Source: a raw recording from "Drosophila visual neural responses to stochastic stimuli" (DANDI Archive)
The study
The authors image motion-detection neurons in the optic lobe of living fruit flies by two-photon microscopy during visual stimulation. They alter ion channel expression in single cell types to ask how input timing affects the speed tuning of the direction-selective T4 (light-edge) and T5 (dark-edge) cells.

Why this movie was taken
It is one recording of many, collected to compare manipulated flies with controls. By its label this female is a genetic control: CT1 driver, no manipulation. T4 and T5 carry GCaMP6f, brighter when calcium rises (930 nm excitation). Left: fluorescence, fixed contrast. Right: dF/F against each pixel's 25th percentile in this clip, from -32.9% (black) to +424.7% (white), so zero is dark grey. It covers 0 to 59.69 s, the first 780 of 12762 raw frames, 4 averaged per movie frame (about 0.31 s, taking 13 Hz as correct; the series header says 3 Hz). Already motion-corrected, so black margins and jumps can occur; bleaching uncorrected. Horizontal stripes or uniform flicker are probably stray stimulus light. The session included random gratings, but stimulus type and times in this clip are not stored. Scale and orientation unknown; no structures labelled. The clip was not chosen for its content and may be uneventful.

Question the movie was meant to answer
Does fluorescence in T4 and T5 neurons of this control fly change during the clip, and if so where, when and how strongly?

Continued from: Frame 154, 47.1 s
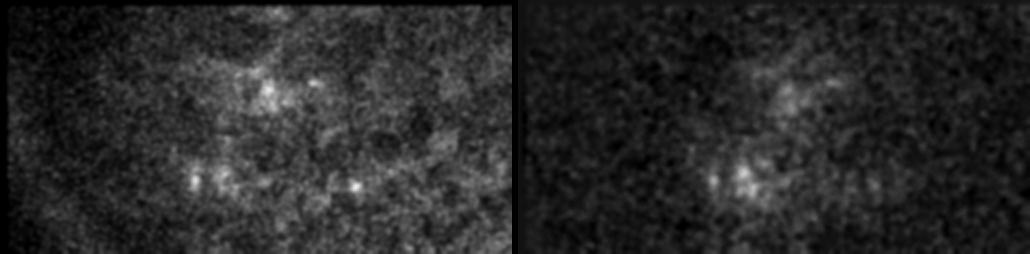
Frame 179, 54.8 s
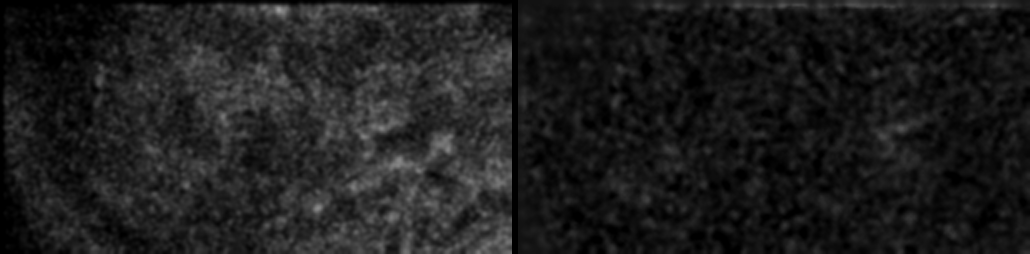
The T4/T5 population carried the inward wave to its end, then produced two smaller local responses. At 47.4 s the wave was still strong, with spots of about 250-350% dF/F: its lower part lay along the lower left of the rounded neuropil and its upper part above and around the bent band. By 47.7 s both had reached the outer left rim at about 150%, and by 48.3-48.6 s little or nothing was left. The wave therefore ended on the same rim as at 35.4-35.7 s.

From 50.2 to 51.1 s neurites at the upper end of this rim rose weakly, to roughly 100%, and were silent again by 51.4 s. From 52.9 to 54.5 s two separate groups in the right-hand neuropil, inward of and below the resting bead, rose to very roughly 100-160%, brightest at 53.5 s. By 54.8 s only a weak remnant of the upper one persisted.

The bead remained visible, so lasting focus loss is unlikely, though finer strands on the right suggest some focus change. These responses stayed in place for about 1-2 s, unlike the sweeps, and probably reflect weaker or less suitable motion, or stimuli mostly outside these receptive fields. Spontaneous firing is also possible, so pauses are not always silent.

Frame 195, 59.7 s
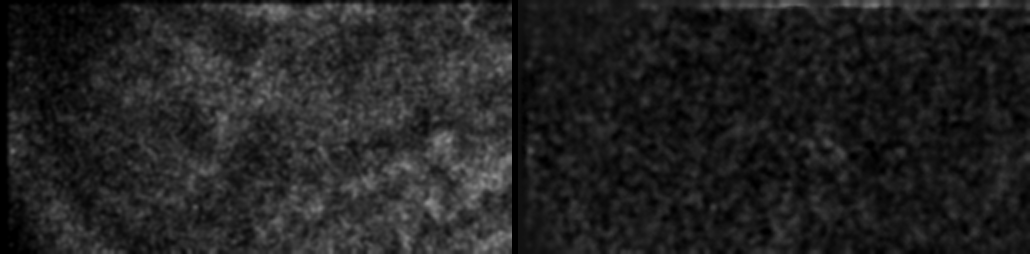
The T4/T5 population rested from 55.1 to 56.3 s, gave one more scattered response, and ended the clip near baseline. It began faintly at lower left at 56.6 s and in mid-field spots at 56.9 s. At 57.2 s the lower-left corner and several neurites around the right-hand bead were up at roughly 100-200% dF/F. The strongest signal came at 57.5 s in a cluster at lower right, with spots near 290%, and the lower-left streak of neurites followed at 57.8 s. By 58.2 s most had faded. At 58.8 s a short neurite near the right edge rose to very roughly 200%, then fell by 59.4 s, leaving at most a faint mid-field patch.

The bead stayed in place, so these are probably real calcium changes, though focus may sharpen some strands. Onsets within about a second in distant groups suggest common visual drive. The groups follow one another, but no single front crosses the neuropil. The uniform background was rising again, so a brightening stimulus may be responsible.

Over the clip, this control's T4/T5 neurites responded in local, brief episodes, the strongest above 400% dF/F and several sweeping between neighbours in opposite directions. Motion across retinotopic maps remains the best explanation, but stimulus times are needed to test it.

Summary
T4 and T5 compare delayed inputs from neighbouring points of the eye and depolarise to motion in one preferred direction; the resulting calcium brightens GCaMP6f. The clip opens on a brief response at 0.3 s, followed by rest from about 4 s. Neurites of the bent band, lower left and right side then responded in turn at 7.7-9.8 s. Four sweeps dominate the rest. At 11.4-13.8 s and 23.4-25.8 s activity ran from the left toward the right-hand neuropil; at 33.5-35.7 s and 45.5-48.0 s it ran back from the right edge to the outer left rim. Two silences of almost nine seconds followed the first and third sweeps. Slower, scattered activity came at 27.7-33 s, and weak local responses at 50.2-51.1, 52.9-54.5 and 56.6-59.1 s; the clip ended near baseline. Handover between neurites that stayed in place suggests motion crossing retinotopic maps. Three control flies from the same dataset show sweeps at about 12, 24, 34 and 46 s in the same order of directions, which strongly suggests a shared stimulus schedule.

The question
Yes, fluorescence changes strongly, locally and repeatedly, and the movie answers where, when and how strongly. The neurites are near baseline at 14.5-23.1 and 36.0-45.2 s. Spots in the sweeps at 11.7-13.2, 33.5-34.8 and 46.2-46.5 s reach or exceed the dF/F scale (above roughly 400%), so true peaks are unknown; other responses reached about 100-390%. Individual spots often rose and fell within 0.3-1 s, but one mid-field spot stayed lit for about 4 s. The answer is partial on location and cause: layers are unlabelled, T4 can be separated from T5 only by inference, focus changes may contribute, and without stimulus times no response can be tied to motion with certainty. One control fly says nothing about the manipulation.

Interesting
1. The same region was swept in opposite orders, left to right at 12 and 24 s and right to left at 34 and 46 s. Dendrites of mixed subtypes, or closely packed lobula plate layers, could explain this. I am sure of the orders, less of the anatomy. Aligning stimulus times and labelling single subtypes would test it.

2. A uniform background, probably stray stimulus light, brightened around the sweeps at 12 and 34 s and dimmed around those at 24 and 46 s, so these may be light edges and dark edges. The far-left strip responded only to the first pair, in opposite orders, and a similar strip in another control behaved alike. It may be the T4 dendrites in medulla layer 10. Confidence is moderate. Presenting light and dark edges separately, with T4 or T5 labelled alone, would test it.

3. Saturated spots fell to roughly 150-290% within 0.3 s and mostly below 100% within 0.6 s (34.5-35.1 s), and the cells stayed quiet for long periods while the screen was probably lit. Clearance may be fast, perhaps helped by inhibition, with little spontaneous activity. Clipping and focus limit this reading. Faster volumetric imaging with a calcium-independent marker, and recordings with a grey screen, would help.

